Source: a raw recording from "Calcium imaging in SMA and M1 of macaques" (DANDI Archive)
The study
The authors image projection neurons in deep layers of the supplementary motor area (SMA) and primary motor cortex (M1) of four rhesus macaques, at rest or during an arm-reaching task, using a head-mounted one-photon miniscope and an implanted gradient-index lens.

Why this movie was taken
It is one of many recordings collected to compare activity between rest and reaching and to examine synchrony and sequences. Here, awake female macaque Q, 5 years old, rests without a task or stimulus; the field is in SMA. AAV-delivered GCaMP6f, mainly in projection neurons, brightens as calcium rises with firing. Left: raw fluorescence, mostly out-of-focus glow. Right: same field as dF/F, spatially band-passed, above each pixel's 25th percentile, black 0 to white +4.9% (asinh scale); active neurons appear as bright spots, fine speckle is noise, and tissue movement can outline vessels or steady spots. The clip has 200 frames over 0 to 59.64 s, about 0.3 s apart, each averaging three raw frames (about 10 Hz), so faster changes are blurred. It was cut around one randomly chosen event from the authors' table, near the recording's end, and may be uneventful. No motion or bleaching correction is stated; spatial scale is not recorded; orientation may be rotated or mirrored.

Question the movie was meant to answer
Which SMA neurons, if any, change calcium at rest, when, and how are their changes related in time?

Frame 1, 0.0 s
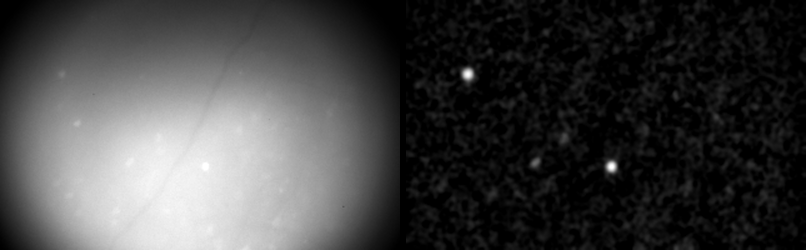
The tissue is deep-layer SMA cortex in an awake, resting macaque, where projection neurons carry output to M1, the striatum, the brainstem and the spinal cord. SMA is known from other work to help prepare and sequence movements, and its neurons also fire without a task. When a neuron spikes, voltage-gated channels let calcium into the soma; GCaMP6f binds it and brightens within tens to hundreds of milliseconds, then fades as pumps and buffers clear the calcium. A burst therefore outlasts its spikes in this signal, and single spikes may go undetected. The recording asks which cells become active spontaneously, and whether they do so together, in order or independently.

As the clip opens, activity is sparse. Two well-separated neurons are already high in calcium: one beside the blood vessel that crosses the field, also the brightest soma in raw fluorescence, and one far across the vessel, near the edge of the field. Both probably fired just before or at this moment, but one frame cannot show whether they started together. Two cells between them are weakly elevated, near the noise. Many other somata are visible in raw fluorescence but sit near their own baseline, so they express GCaMP yet are probably firing little.

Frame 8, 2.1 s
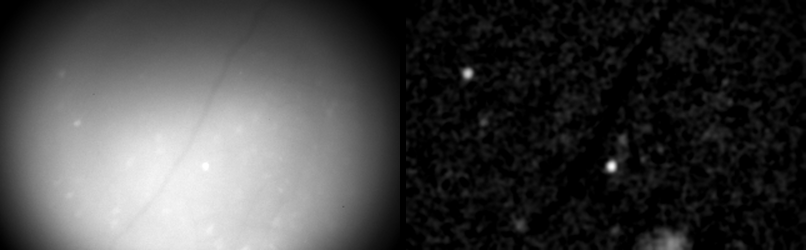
The two active neurons begin to diverge, which argues against a shared drive holding both in step. The cell at the far edge dims gradually yet stays well above baseline, while the one beside the vessel stays high. GCaMP6f usually fades within about a second of a brief burst in other work, so both probably kept firing, the edge cell at a falling rate. A large calcium load or bleaching could also contribute. One of the two weak cells between them sinks into the noise by about 1.2 s, consistent with calcium clearance.

From 1.2 s a broad patch, much wider than a soma, brightens at the field margin on the vessel-side neuron's side. It may be out-of-focus neurons or neuropil becoming active. However, the vessel also darkens by 1.8–2.1 s, so tissue movement or a blood-volume change could contribute. A faint spot near the vessel-side neuron appears over the same frames and is too weak to call firing.

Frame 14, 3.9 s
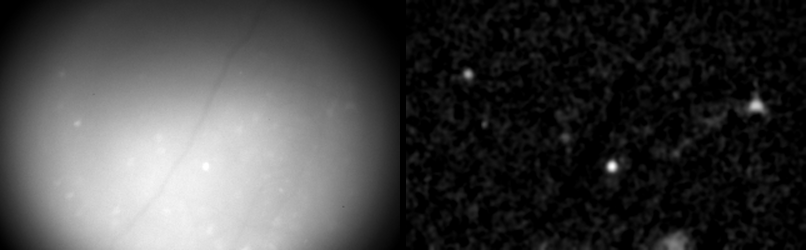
A third neuron switches on, far from the vessel and on the same side as the vessel-side cell. Its calcium is barely distinguishable from noise at 3.3 s, clear at 3.6 s and much higher at 3.9 s. This fast, local rise fits a burst of spikes opening calcium channels; movement is unlikely, because the other active somata stay in place. The cell's tapered body and short process look like a pyramidal neuron with calcium in its proximal dendrites, perhaps carried there by back-propagating spikes, though overlapping cells could look similar. A faint band beside it at 3.9 s may be neurites or neuropil.

The other two neurons show no matching rise: the vessel-side cell stays high and the edge cell keeps dimming. The three therefore share no common onset here, and one staggered onset does not establish a sequence. The faint spot near the vessel-side cell fades by about 3.3 s, while the broad marginal patch persists, its origin still unresolved.

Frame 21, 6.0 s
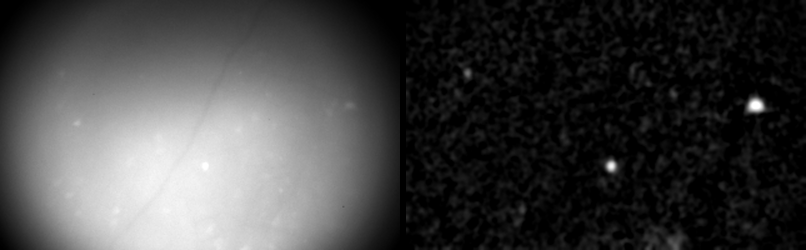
The third neuron keeps loading calcium, so it probably fired for a second or more rather than in one brief burst. Its soma climbs until about 4.8 s and then holds at the top of the display range, so its true peak is hidden, and it now also stands out in raw fluorescence. The tapered process and the flared base stay visible through most of the rise, which supports a pyramidal soma with proximal dendrites. By 6.0 s the process has sunk into the noise while the soma remains bright. Thin dendrites have more membrane per volume and usually clear calcium faster, so firing may be easing, though noise or a small focus shift could also hide so faint a process.

The edge cell falls close to baseline and the vessel-side cell dims only modestly, so the three neurons are decaying or rising on separate schedules. The faint band beside the third neuron fades, and the broad marginal patch weakens without clarifying its origin.

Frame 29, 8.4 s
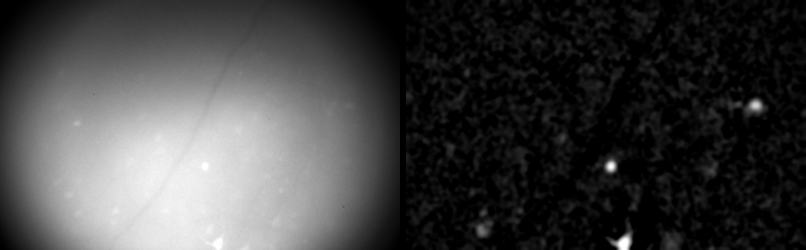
A fourth neuron, at the field margin on the vessel-side neuron's side, fires strongly, and two weaker sources rise with it. Its small spot appears between 6.0 and 6.6 s, stays modest through 7.5 s, then jumps from 7.8 s and is brighter still at 8.4 s, also lighting up in raw fluorescence. This slow start and steep rise fit a few spikes followed by a denser burst. Its branching outline suggests calcium in proximal dendrites as well as the soma. The broad marginal patch remains beside it, so the two sources are at least partly separate.

A wider source across the vessel follows the same two steps, a small rise from 6.3 s and a jump at 7.8 s. A small source farther out on the fourth neuron's side also brightens by 6.9 s and then fades. Shared input could recruit all three, although both companions are weak and one coincidence may be chance. The vessel darkens at 8.1–8.4 s, but movement or a blood-volume change explains such local, stepwise rises poorly.

The third neuron dims steadily meanwhile, consistent with clearance after its firing eased; the edge cell sinks into the noise and the vessel-side cell stays high.

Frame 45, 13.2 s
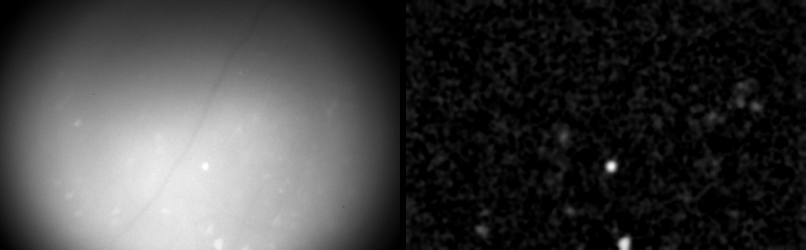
The third neuron clears its calcium while the fourth is held high by renewed firing. The third brightens slightly at 9.3 s, with its flared base and a trace of its process visible again, so it may have fired a few more spikes, though a small focus shift could look similar. It then fades to a weak spot by 13.2 s and no longer stands out in raw fluorescence. A decay over about four seconds is slower than GCaMP6f usually shows after one burst, so firing probably tapered off.

The fourth neuron loses its branching outline by 9.3 s while its soma stays very bright, consistent with faster calcium clearance from thin dendrites. In raw fluorescence its soma recovers slightly near 10 and again near 12 s before falling, so further spikes probably interrupted the clearance. The wider source across the vessel brightens again at about 12 s as well, after the vessel's darkening has eased; this makes a cellular origin more likely and repeats its earlier pairing with the fourth neuron. The vessel-side neuron remains high and matches neither time course.

Beside the third neuron, a small source is clearest at 10.8–11.7 s, then becomes diffuse; it could be a neighbour or neurites. The broad marginal patch fades.

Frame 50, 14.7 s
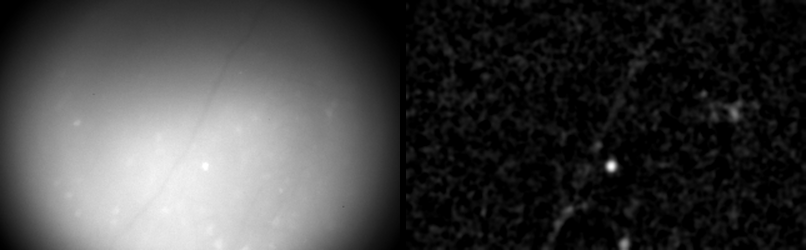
The fourth neuron is now clearing calcium faster than it did earlier. Its soma falls steadily from very bright at 13.2 s to modest by 14.7 s and dims in raw fluorescence too, so its firing has probably become sparse, leaving pumps and buffers to lower its calcium. The vessel-side neuron stays high, so the two remain uncoupled. Its long plateau suggests sustained firing, though an unusually slow calcium or indicator signal is also possible.

A fifth neuron probably switches on as the fourth dims. The signal appears at about 14.1–14.4 s and strengthens by 14.7 s, centred about two soma widths from the third neuron, whose own site stays near noise. It is therefore a neighbour and not the third neuron firing again.

From 14.4 s a thin strand also brightens. Its upper part coincides with the vessel, where movement or a fall in blood volume could contribute. Its lower part leaves the vessel and runs separately to the field margin, as a neurite filling with calcium would. A small spot beside the vessel-side neuron lies on the same strand. Across the vessel, the wider weak source fades into the noise by 14.4 s.

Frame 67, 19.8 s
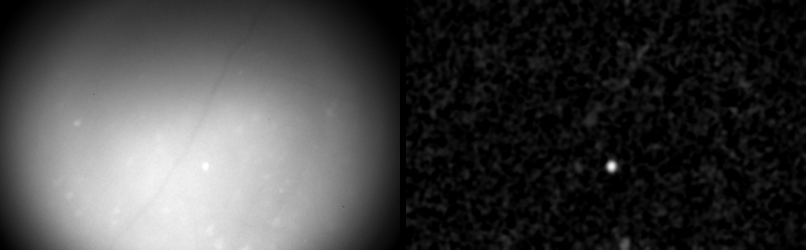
The fifth neuron completes its first calcium rise and then clears. At 15.3–15.6 s it shows a soma with short flared processes, which fits calcium in proximal dendrites; it then contracts to a soma-sized spot and fades into the noise by 19.8 s. The third neuron nearby adds nothing to this and reaches baseline.

The strand beside the vessel stays bright until about 16.2 s, then dims within about half a second. Its lower part lies clear of the vessel, so a neurite that filled with calcium for about two seconds explains it better than a blood-volume change. The small spot on it, next to the vessel-side neuron, fades more slowly and may be another weakly active cell or a thicker part of the same neurite.

The fourth neuron stays modestly elevated and rises again near 16.5 and 18.6 s, so it probably fires a few more spikes without clearing fully. As it rises at 16.2–16.8 s, the small source that accompanied it near 6.9 s brightens again, and another blurred source between them appears briefly. This second coincidence makes shared input more plausible, but the companions remain weak. The vessel-side neuron remains high throughout.

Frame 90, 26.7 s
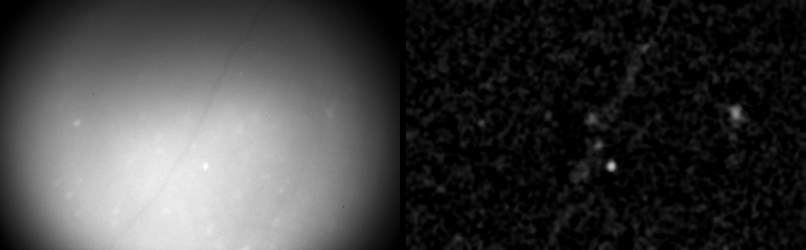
A cell just across the vessel from the vessel-side neuron fires abruptly, and the fourth and fifth neurons have separate bouts. The vessel-neighbouring cell is in the noise at 23.7 s, appears at 24.3 s and peaks at 24.6 s with a tapered outline, probably a burst that also loaded a proximal dendrite; its calcium halves in about two seconds. Little of the vessel is outlined at that moment, so movement is an unlikely cause.

The fourth neuron peaks earlier, at about 21 s, with its branching outline restored, then fades into the noise by about 24.3 s. The small source on its side that rose with it before rises with it again at 20.1 s.

Across the vessel, the original edge cell gives only a faint flicker near 22 s. A small neighbouring cell, not the edge cell, brightens to 23.4–23.7 s and stays modestly elevated. The vessel-side neuron begins a slow decline from about 22 s, so its plateau was not fixed; lower firing is likely.

The fifth neuron rises gently from about 24 s and steeply at 26.1–26.7 s, its second bout. The vessel brightens by 26.4–26.7 s, and movement or blood volume could add to weak signals along it.

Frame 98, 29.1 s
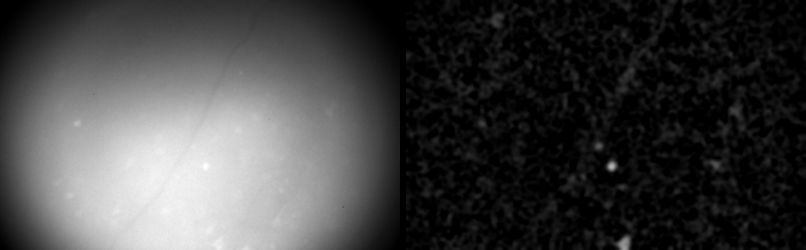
The fourth neuron begins a new bout of firing as the fifth neuron clears calcium. At the fourth neuron's marginal site a signal first appears at 28.5 s, and by 28.8 s a soma is bright with a flared outline. By 29.1 s it also stands out in raw fluorescence, so a rapid burst probably loaded its soma and proximal dendrites.

Two weaker sources rise with it. The small source on its own side, which accompanied its bouts near 6.9, 16.5 and 20 s, brightens from 28.8 s, and a wide source near the margin across the vessel appears at 29.1 s. Repeated matching of this kind suggests some shared drive to a few cells, although the companions are close to noise and spikes cannot be resolved within 0.3 s.

The fifth neuron briefly shows a tapered process at 27.0 s, then fades to a weak signal by 29.1 s. The vessel outline persists through that decline, which supports a neuronal origin. A faint process also runs in from the margin across the vessel at 27.0 s. The vessel-side neuron stays well above baseline but dims slowly, and the small spot beside it persists, consistent with weak ongoing activity.

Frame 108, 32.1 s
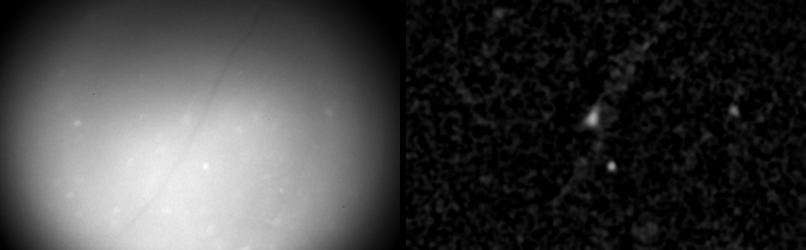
The cell just across the vessel from the vessel-side neuron fires a second bout. Its soma is indistinguishable from noise at 31.5 s, yet by 32.1 s it is bright, with the same tapered outline as in its burst near 24.6 s, and is faintly visible in raw fluorescence. A spike burst probably loaded its soma and a proximal dendrite. The vessel brightens along its length at the same time, so movement or blood volume may exaggerate the taper. Neither easily explains so strong and local a soma signal.

The fourth neuron's latest bout is brief: it dims by 29.7 s and reaches the noise by about 31 s, consistent with a short burst and prompt calcium clearance. The wide source near the margin across the vessel peaks at 29.7–30.0 s and then fades over the next few seconds, so it followed the fourth neuron's rise closely. As the fourth falls, the fifth neuron rises again at 30.6 s and then weakens, its third bout.

The strong onsets of the fourth, the fifth and the cell beside the vessel are thus seconds apart. The vessel-side neuron continues its slow decline, while the small spot beside it fades.

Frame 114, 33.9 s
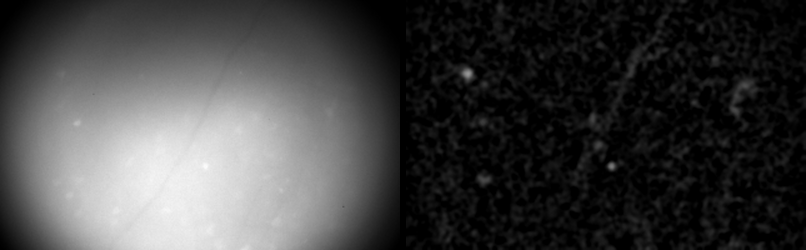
The original edge cell at the far margin across the vessel fires again just as the cell beside the vessel clears its calcium. The marginal soma is in the noise at 32.1 s, appears at 32.4 s, brightens by 32.7 s and is still high at 33.9 s, so it probably kept firing after its first spikes. It occupies the same place as the edge cell that was bright when the clip opened. The cell that switched on near 32 s loses its taper within a frame or two and is near the noise by 33.9 s, consistent with one short burst followed by calcium clearance. The vessel outline persists through that decline, which supports a neuronal origin.

A weaker source on the marginal neuron's side of the vessel appears at 33.3 s and persists, probably a modestly active cell. The small spot beside the vessel-side neuron returns from 32.7 s, while that neuron dims further. At 33.9 s a faint, curved signal appears beside the fifth neuron, too diffuse to assign to one cell. Onsets remain staggered.

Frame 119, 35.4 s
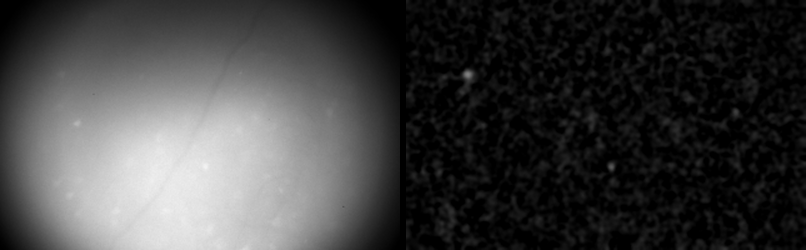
The imaged population falls nearly quiet, leaving two clearly active neurons on opposite sides of the vessel. The neuron at the far margin dims only slightly after 33.9 s and stays well above baseline, about three seconds after its onset. Either continued spiking or slow clearance in this cell could hold it there; its first decline, from the start of the clip, was also slow. The vessel-side neuron also persists but is much weaker than in its earlier plateau, probably because it is firing less.

The weaker source near the marginal neuron loses its signal by 34.5 s, and the small spot beside the vessel-side neuron fades by about 35.1 s. The curved signal near the fifth neuron breaks into two faint spots, then sinks into the noise by 35.1 s. The vessel outline weakens over the same period, so movement or blood volume may have shaped these weak signals. The marginal neuron outlasts that change, which supports real neuronal activity. A faint spot at the fifth neuron at 35.4 s is too weak to count as an onset.

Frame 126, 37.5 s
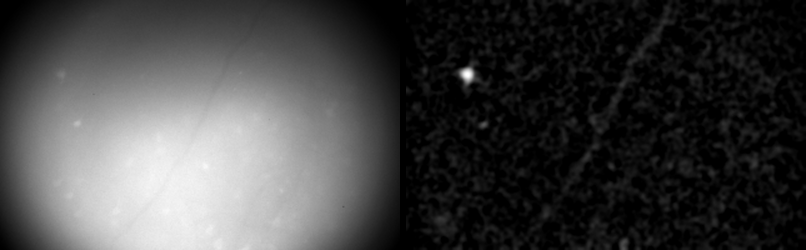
The neuron at the far margin fires a second, stronger bout before its calcium has cleared from the first. It dims slightly to 36.3 s, begins rising by 36.6–36.9 s and is far brighter by 37.5 s, when its soma also stands out in raw fluorescence. A short taper from about 37.2 s may be calcium in a proximal dendrite. The vessel brightens alongside, but movement or blood volume poorly explains so strong and local a rise. The fourth neuron begins a small rise at 37.2–37.5 s, a little later.

Just across the vessel from the vessel-side cell, the neuron active near 24.6 and 32.1 s switches on again by 35.7 s and then fades almost to noise by 37.5 s, consistent with a brief third burst. Its onset precedes the vessel outline, which strengthens the case for spiking.

The vessel-side neuron sinks close to baseline by 37.5 s. Its long plateau was therefore a state that could end; lower firing is likely, and bleaching fits poorly because the fall began only after some 20 s of steady signal. The small cell near the marginal neuron remains weakly elevated and shows no step with its neighbour's strong rise.

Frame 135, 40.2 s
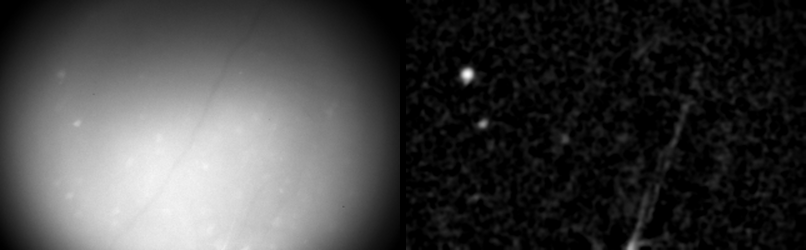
Long neurites next to the fourth neuron's site probably fill with calcium. By 40.2 s at least two thin, nearly parallel strands run from the field margin deep into the tissue, are brightest at the margin, and are faintly visible in raw fluorescence. None is evident at 39.6 s, so they fill within about half a second. This fits a strong burst spreading into apical dendrites by back-propagating or dendritic spikes. The fourth neuron's soma rises only modestly at 37.5–39.3 s and is back near noise when the strands appear, so a cell just beyond the field is the likelier owner. The strands follow no dark vessel in raw fluorescence and the known vessel shows no matching outline, so a vessel or general movement is unlikely.

The far-margin neuron stays high and dims only modestly after about 38.4 s, through easing firing or slow clearance. The small cell near it strengthens by 39.0 s after the vessel outline weakens, so it is now probably active, not a movement artefact. A weaker soma between that cell and the vessel is clearest near 39.3–39.6 s, then fades.

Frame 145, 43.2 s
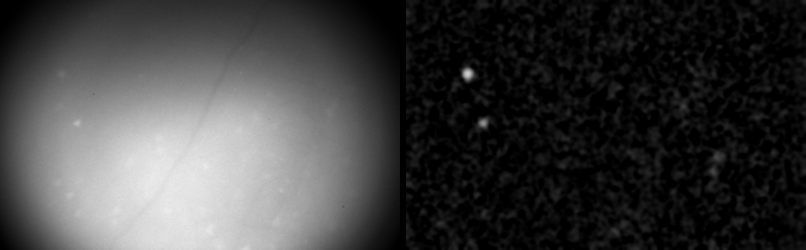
The presumed neurites beside the fourth neuron's site clear their calcium within about two seconds. The paired strands blur and weaken by 40.8 s, their far parts fade into the noise around 41.1–41.7 s, and a small signal at the field margin is the last to go, near 42.3 s. This order fits faster clearance from thin distal dendrites than from a thicker trunk or soma, and a decay this short fits one burst without sustained firing. It favours dendrites over a second vessel, although brief movement is not excluded.

The far-margin neuron dims smoothly, having lost about half its signal in the four seconds after its peak. With no renewed rise, slow clearance of a large load is as likely as firing at a declining rate. The small cell near it stays modestly elevated. The weaker soma between them and the vessel lingered until about 41.1 s, longer than the previous note implied.

A faint source appears at 42.3 s on the vessel-side neuron's side of the vessel, well away from both the third and fifth neurons, and persists as two adjacent spots at 43.2 s. Another cell is probably becoming weakly active there. The vessel-side neuron stays near baseline.

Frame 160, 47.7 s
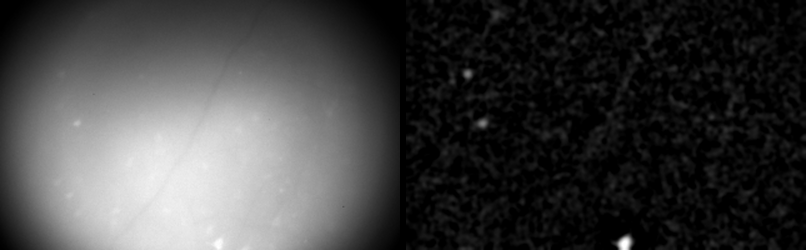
The fourth neuron fires its strongest bout so far, and two of the sources that rose with it before rise again. Its marginal soma brightens slowly from 44.1 s, jumps at 45.0 s, reaches the top of the display range by 45.6 s and shines in raw fluorescence through 47.7 s. Spiking probably continued, though its true peak is hidden. A branching outline, with a faint process running into the tissue at 45.6 s, fits calcium in proximal and possibly apical dendrites. The process fades while the soma stays bright, again suggesting faster dendritic clearance.

The wide source near the margin across the vessel, last seen near 29–30 s, reappears at 45.3–45.6 s and then weakens. Both of its clear rises therefore fall within about half a second of the fourth neuron's, which suggests shared input, though two events cannot prove it.

The paired spots become one stronger soma by 43.8–44.7 s, a brief calcium rise in a cell separate from the third and fifth neurons. As it fades, the adjacent small source that has accompanied the fourth neuron brightens weakly, which gives the elongated shape. The far-margin neuron keeps dimming while its small neighbour stays modestly elevated.

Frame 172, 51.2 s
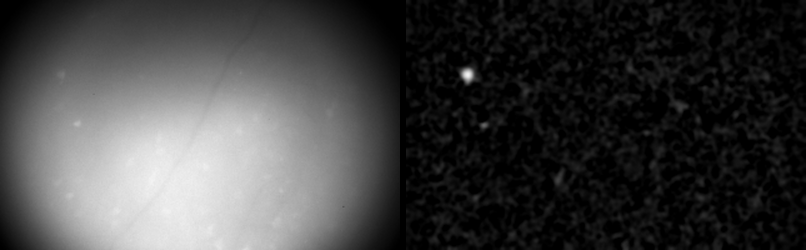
The neuron at the far margin across the vessel begins a third bout of firing since 32 s as the fourth neuron clears its calcium. Its soma is still dimming at 49.5 s, jumps by 50.0 s, climbs further to 51.2 s and reappears in raw fluorescence. Spiking therefore probably continued for about a second, with a short taper suggesting some calcium in a proximal dendrite. Its small neighbour keeps weakening meanwhile, so the two are not driven in step, and tissue movement explains the rise poorly.

The fourth neuron falls progressively from 48.3 s to near noise by 51.2 s. This fits pumps and buffers clearing a large load after firing eased.

A weak, elongated source on the far-margin neuron's side of the vessel also appears by 50.0 s and fades by 51.2 s. It lies well away from the cell that burst near 24.6, 32.1 and 35.7 s, which stays silent here, so it is a different cell or a neurite. The two onsets nearly coincide, but one faint pairing does not establish synchrony.

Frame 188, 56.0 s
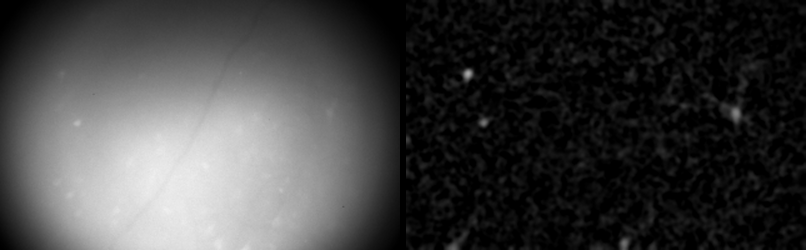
The fourth and fifth neurons, both on the vessel-side cell's side of the vessel, start separate bouts while the far-margin neuron clears its calcium. The fourth neuron flickers at 53.0 s, is bright by 54.5 s and weaker by 56.0 s, consistent with a moderate burst. The fifth neuron is in the noise at 55.1–55.4 s, appears at 55.7 s and is clear at 56.0 s. Faint processes reaching toward the vessel suggest that calcium also entered its proximal dendrites. The third neuron, its neighbour, stays silent. The fourth leads the fifth here by about a second and a half, whereas in earlier bouts the fifth rose first, so the pair shows no fixed order and independent, intermittent firing fits.

Across the vessel, the far-margin neuron stays high until about 52.7 s, then dims gradually at much the same pace as after its previous bout. Such a repeatable decline could reflect slow clearance in this cell as well as tapering firing. Its small neighbour strengthens modestly from 53.6 s, again out of step. An elongated source at another margin on that side appears at 55.7–56.0 s; it could be a cell or neurite.

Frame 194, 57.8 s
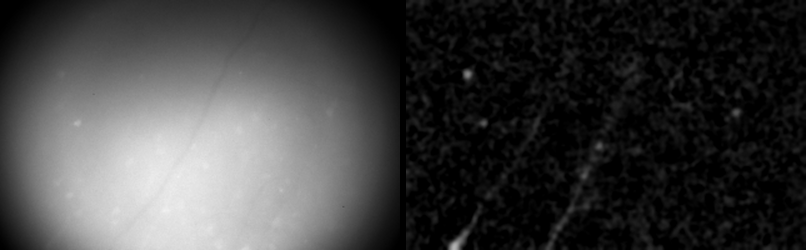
Two long, nearly parallel strands probably fill with calcium along dendrites. The elongated source at the margin across the vessel now looks like a neurite: it weakens after 56.0 s, brightens again at 57.5 s, and by 57.8 s extends as a thin process far into the tissue, brightest at its base. This fits an apical dendrite of a cell near or beyond the margin, loaded by back-propagating or dendritic spikes.

A second, beaded strand appears first along its middle at 57.2 s and lengthens by 57.8 s. Its upper part follows the vessel, but its lower part takes the same separate path to the margin that lit up near 15 s. The vessel itself shows no matching change now, so a recurrently active neurite is more likely than movement or blood volume. The two strands brighten within about half a second of each other, which could reflect shared input or chance.

The fifth neuron dims, losing its processes by about 57.2 s, and the fourth neuron reaches noise, consistent with clearance after short bouts. The far-margin neuron and its small neighbour also weaken.

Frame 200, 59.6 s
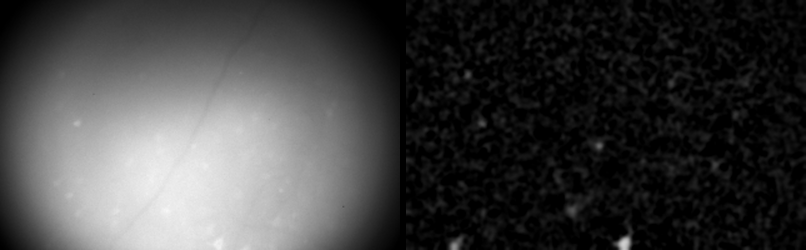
The fourth neuron, judging by its marginal site, begins another burst while the two dendrite-like strands clear their calcium. Its soma is barely detectable at 58.7 s, bright by 59.0 s and tapered by 59.6 s, so calcium probably entered a proximal dendrite too. It rises about three seconds after the fifth neuron, which has now faded close to the noise. Because the fourth was also active just before the fifth, intermittent alternation remains as likely as a fixed sequence. The small source that accompanied several earlier bouts of the fourth is weakly up again by 59.3–59.6 s.

The strand across the vessel peaks near 58.1 s, then fades from its far end toward its bright base. This again fits faster clearance from thin dendrites than from a thicker trunk or soma; in mouse layer 5 neurons, too, calcium signals are slower in the soma than in dendrites (PMC6974354). The beaded strand also fades, but a soma-sized spot on it outlasts the rest. That spot was active with the strand near 15 s as well, so it may be a cell or a thicker part of the neurite.

The far-margin neuron keeps dimming. The clip ends with sparse, mostly staggered activity and no secure population-wide synchrony.

